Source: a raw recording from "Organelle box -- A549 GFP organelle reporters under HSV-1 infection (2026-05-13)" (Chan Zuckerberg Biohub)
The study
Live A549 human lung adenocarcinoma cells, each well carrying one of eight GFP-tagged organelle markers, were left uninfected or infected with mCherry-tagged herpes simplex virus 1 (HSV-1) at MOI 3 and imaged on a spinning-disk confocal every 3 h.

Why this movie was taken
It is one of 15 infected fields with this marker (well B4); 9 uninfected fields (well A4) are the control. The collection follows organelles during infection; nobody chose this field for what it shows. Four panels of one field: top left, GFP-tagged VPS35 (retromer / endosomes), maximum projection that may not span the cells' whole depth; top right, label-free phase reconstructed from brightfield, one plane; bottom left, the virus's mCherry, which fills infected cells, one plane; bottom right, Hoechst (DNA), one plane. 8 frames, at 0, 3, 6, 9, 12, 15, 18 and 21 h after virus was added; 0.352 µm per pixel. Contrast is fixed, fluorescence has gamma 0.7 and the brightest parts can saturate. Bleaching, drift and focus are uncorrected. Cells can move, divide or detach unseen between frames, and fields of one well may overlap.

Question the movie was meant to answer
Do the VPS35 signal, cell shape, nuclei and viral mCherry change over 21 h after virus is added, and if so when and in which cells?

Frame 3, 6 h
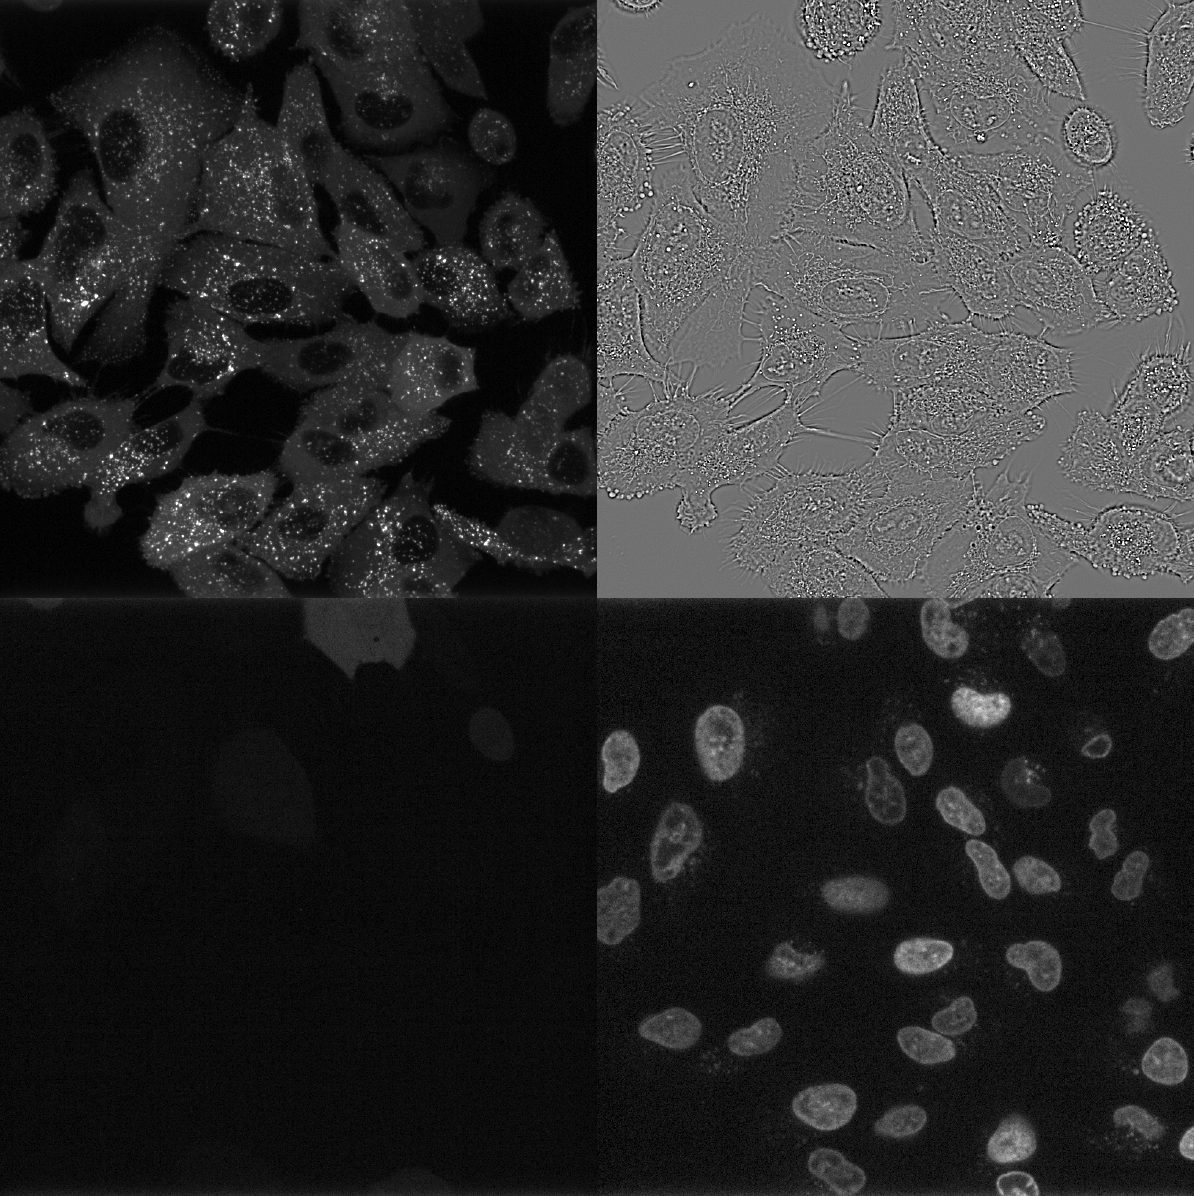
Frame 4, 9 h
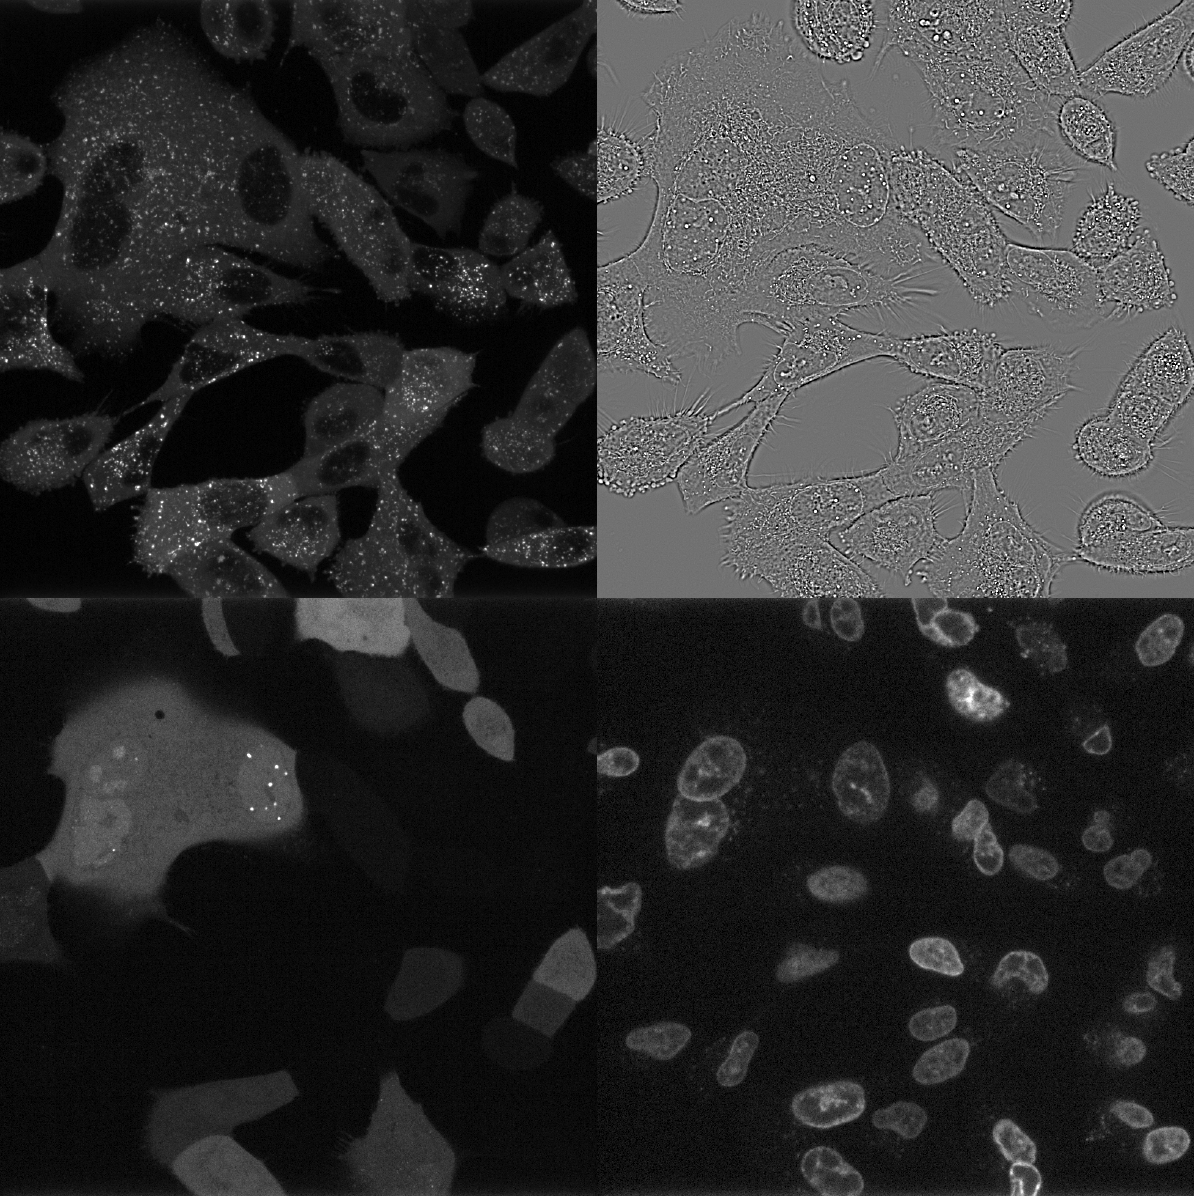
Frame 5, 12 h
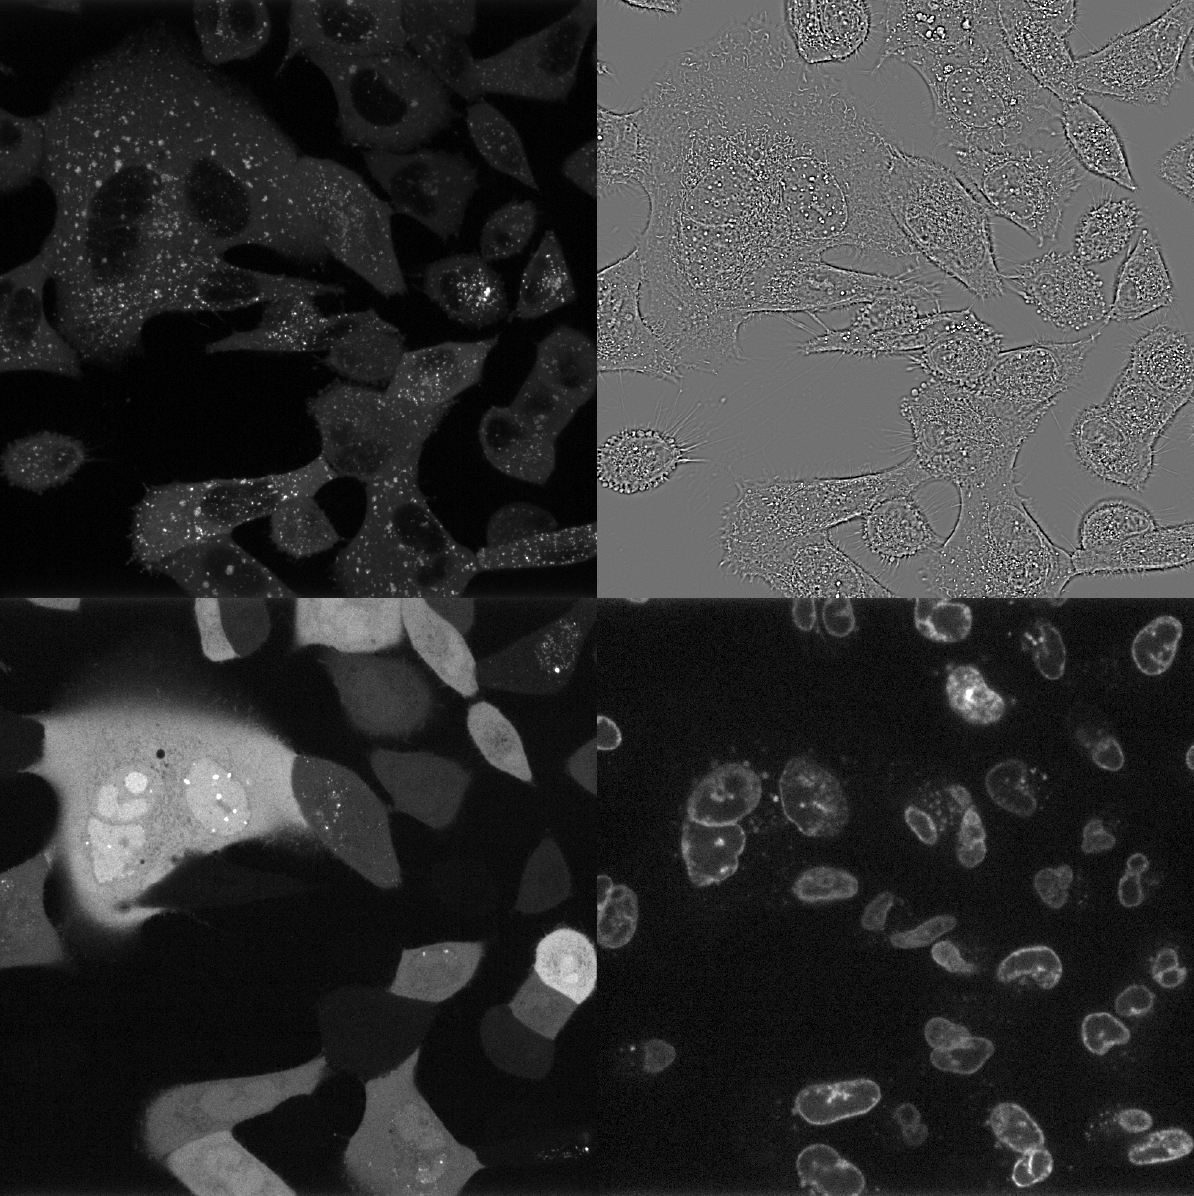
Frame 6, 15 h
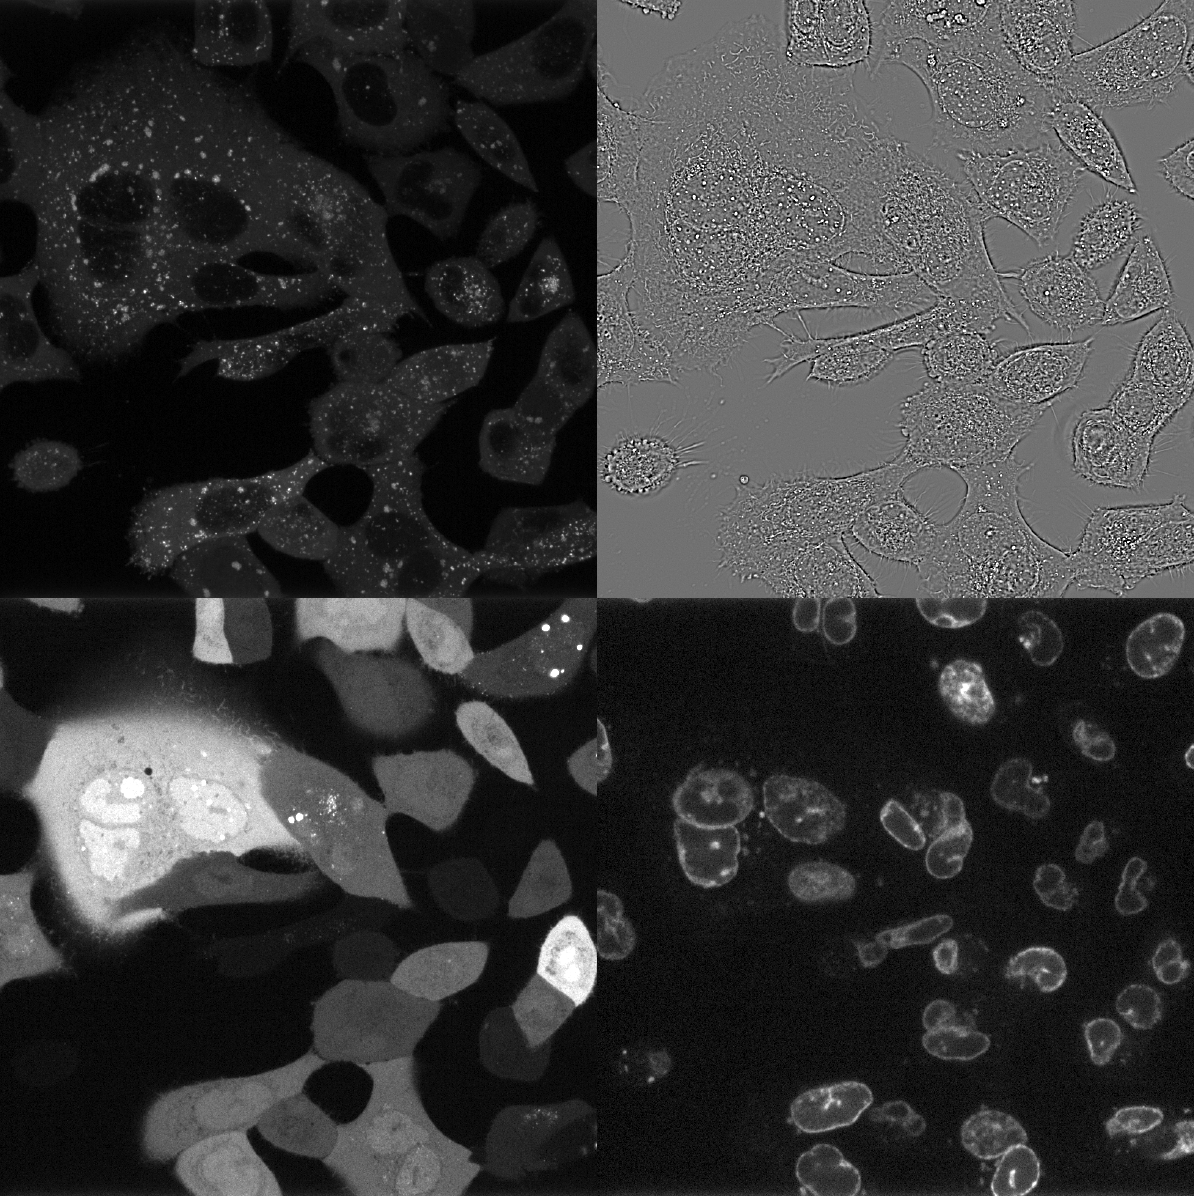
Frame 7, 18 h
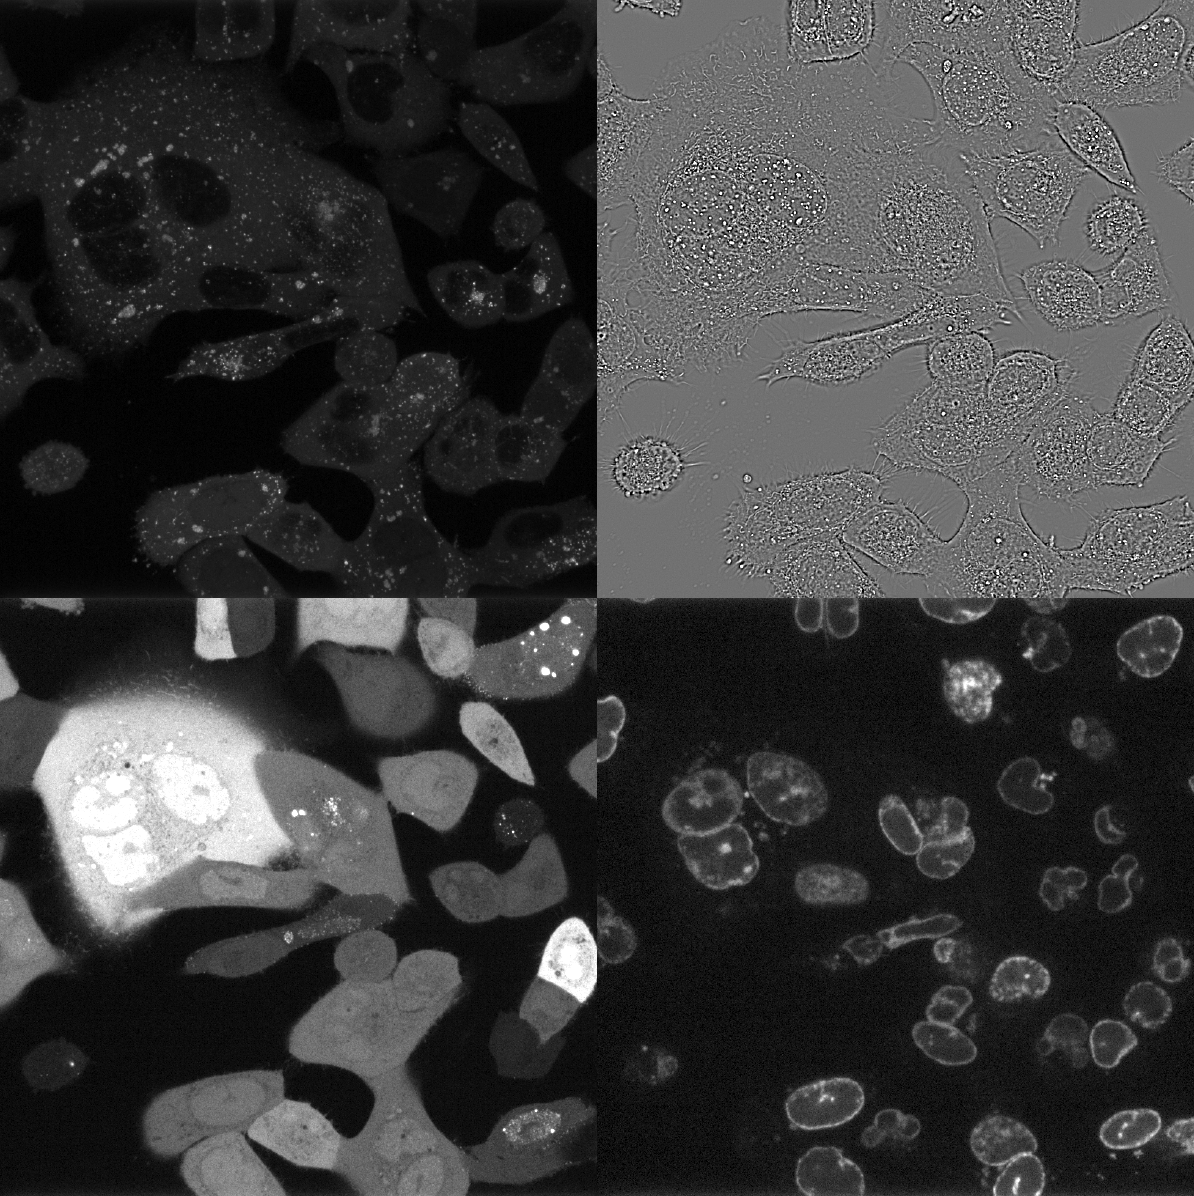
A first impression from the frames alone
The nucleus from the first detectably mCherry-positive partner is the one that displaces least host DNA. At 6 h mCherry is clear in the central cell and barely above background in the left-hand cell, yet the left-hand nucleus already has dark interior areas. After fusion (9 h) the central cell's nucleus shows only discrete mCherry specks while the left nuclei hold broad patches. From 12 h mCherry fills the third nucleus, but its DNA stays granular and only partly rimmed to 21 h. All three nuclei share cytoplasm, so viral protein supply alone is unlikely to explain the difference. Guess: nuclear stage depends on something local to each nucleus, such as viral genome number, genome silencing or cell-cycle state. Alternatively the third nucleus imports viral proteins without much viral DNA replication. Reporter brightness would then be a poor clock for nuclear infection stage.

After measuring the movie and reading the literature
One nucleus lags inside a virus-fused cell
In one herpes-fused cell with three nuclei, the nucleus from the partner that first made viral reporter later kept more of its own DNA spread across half its interior than the other two in a single optical slice, although just before fusion it had looked as hollow as one of them.

Missing first: there is one Hoechst plane, no viral DNA label and no frame between 6 and 9 h, so viral replication in these nuclei and any cause are untested.

Three cells fuse between 6 and 9 h. The right-hand nucleus (R) and the two left ones (L, lower; C, upper) each move about 25 px at fusion; a swap would need 51 µm or more. R therefore very probably comes from the first mCherry-positive partner: at 6 h the R cell reads 21.4, L 16.3, C 12.9, with reference patches at 13.1 and 10.2.

From 12 to 21 h R's Hoechst rim/centre ratio is 1.07-1.26, L's 1.92-2.33 and C's 1.27-1.61; dark interior is 5-10%, 33-64% and 24-32%. R below L is clear; R below C is weaker, with overlapping bootstrap intervals. Nuclear mCherry is equal at 12 h. Uninfected fields stay near 0.7-1.0 and infected ones reach 1.6-2.2.

Several results cut against the first reading. At 6 h R is already as hollow as L (1.50, 1.46), while C, without detectable mCherry, is intact. At 9 h R is not the lowest. R is only half granular: its left and lower edges have a rim. So R seems to stall or refill while its area doubles, and C overtakes it.

The single plane could have produced part of this. At 6 h R is small, dim, wrinkled and overlain by cytoplasm, so its early hollowness is the weakest measurement. Apparent refilling occurs in 11 of 76 hollow links. Later, a plain grazing cut is unlikely, because the mCherry edge on the rimless side is about as steep as elsewhere. The maximum projection affects only GFP.

Unequal nuclei at 12-15 h appear in 2 of 5 multinucleate cells examined: this one and a pair in field_B_4_10 with equal mCherry, whose laggard looks rimmed by 18 h. The other three look evenly hollow, one measured, two by eye. The order of first mCherry could be scored in only 1 of 5, so the inversion is a single case.

The best reading is ordinary variation in nuclear infection stage, here persisting in shared cytoplasm. PMC5671993 describes variable onset and compartment size between separate cells. What remains is one example inside a syncytium; I found none in print. In a syncytium a shared reporter cannot time each nucleus; in single cells published mCherry does track viral gene expression.

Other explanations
1. Single-plane sampling or rotation, about 30%. The slice may pass through a chromatin-rich part of R, and hollow R at 6 h may be an off-centre cut of a wrinkled nucleus in a taller cell. For: one Hoechst plane; R dim before fusion (total 158 at 6 h, 546 at 21 h); GFP over R at 6 h is 0.71 of its ring against 0.37 and 0.30; apparent refilling is not rare, 11 of 76 infected links that began hollow, from 244 links, some of it segmentation. Against: mCherry edge and stable appearance from 12 to 21 h. Best account of the apparent 6 to 12 h refilling.
2. Genuine reversal of chromatin displacement after fusion and swelling, about 8%. For: 1.50, 1.37, 1.11 while area doubles. Against: rival 1, and the 6 h ratio ranges 1.08-1.73 with mask changes.
3. Identity swap at fusion, about 7%: the third nucleus is C, the intact, mCherry-negative one. Against: displacements and neighbours accounted for. No intermediate frame exists.
4. Few or silenced genomes, or cell-cycle state: possible causes under the best explanation, none tested.
5. Noise, bleaching or display clipping: R below L survives bootstrap and within-frame ratios are immune to bleaching; R below C is only moderate.

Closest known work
Nearest opened: PMC5671993 (passages read): onset of HSV-1 mCherry varies by more than 3 h between cells, and compartment size varies from cell to cell. Same: asynchronous nuclear infection. Differs: separate cells, fixed FISH. What is left as new: one case of nuclei differing inside a shared cytoplasm, by Hoechst only.
PMC5161387 (passages read): mCherry correlates with genomes replicating and with viral gene expression. Goes against extending 'poor clock' to single cells; does not address shared cytoplasm.
PMC5138200 (passages read): genomes initiating expression are few and depend on cell type. Possible cause only.
PMC7948757 (passages read): two-colour timestamp virus built because infection is asynchronous; no multinucleate analysis in the passages read.
PMC6832731 (passages read) and PMC13757682 (passages read): chromatin marginalisation with compartment growth; PMC6832731 also nuclear swelling. Same process as in L and C.
PMC5676043 and PMC5750403 (abstracts only): cell-cycle state affects HSV-1 gene expression. PMC3269065 (compartments from single genomes; known from citations) could not be opened.
Searches for binucleate or syncytial HSV nuclei returned nothing on point; open collection, titles and abstracts only. From memory, older work on symmetric compartments in binucleate cells exists; not found, a lead only.

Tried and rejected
Identity swap: displacement and neighbours. Grazing section: mCherry edge per quadrant and GFP void depth; unlikely at 12-15 h, not excluded at 6 h. Mask/background sensitivity and block bootstrap: R below L kept, R below C weak. Uniqueness, against: 4 to 9 of 36-60 bright-mCherry nuclei in four infected movies score as low as R or lower (R itself included where auto-segmented), so low displacement in an mCherry-positive nucleus is not rare. Reversals: 11 of 76 hollow infected links; 1 of 1 in one control. Failed or discarded: automatic L/C split at 12-15 h, replaced by hand-set lines, which also cut imperfectly at 18 h; field_B_4_10 pair at 21 h; a check masks for touching nuclei, which merge neighbours, so only the well-separated lower pair there is used. For the field_B_4_10 laggard at 18 h, a check gives 1.94 and the merged a check mask 1.27, so its recovery rests on a check and on the image. mCherry ratios at 18-21 h: saturated.

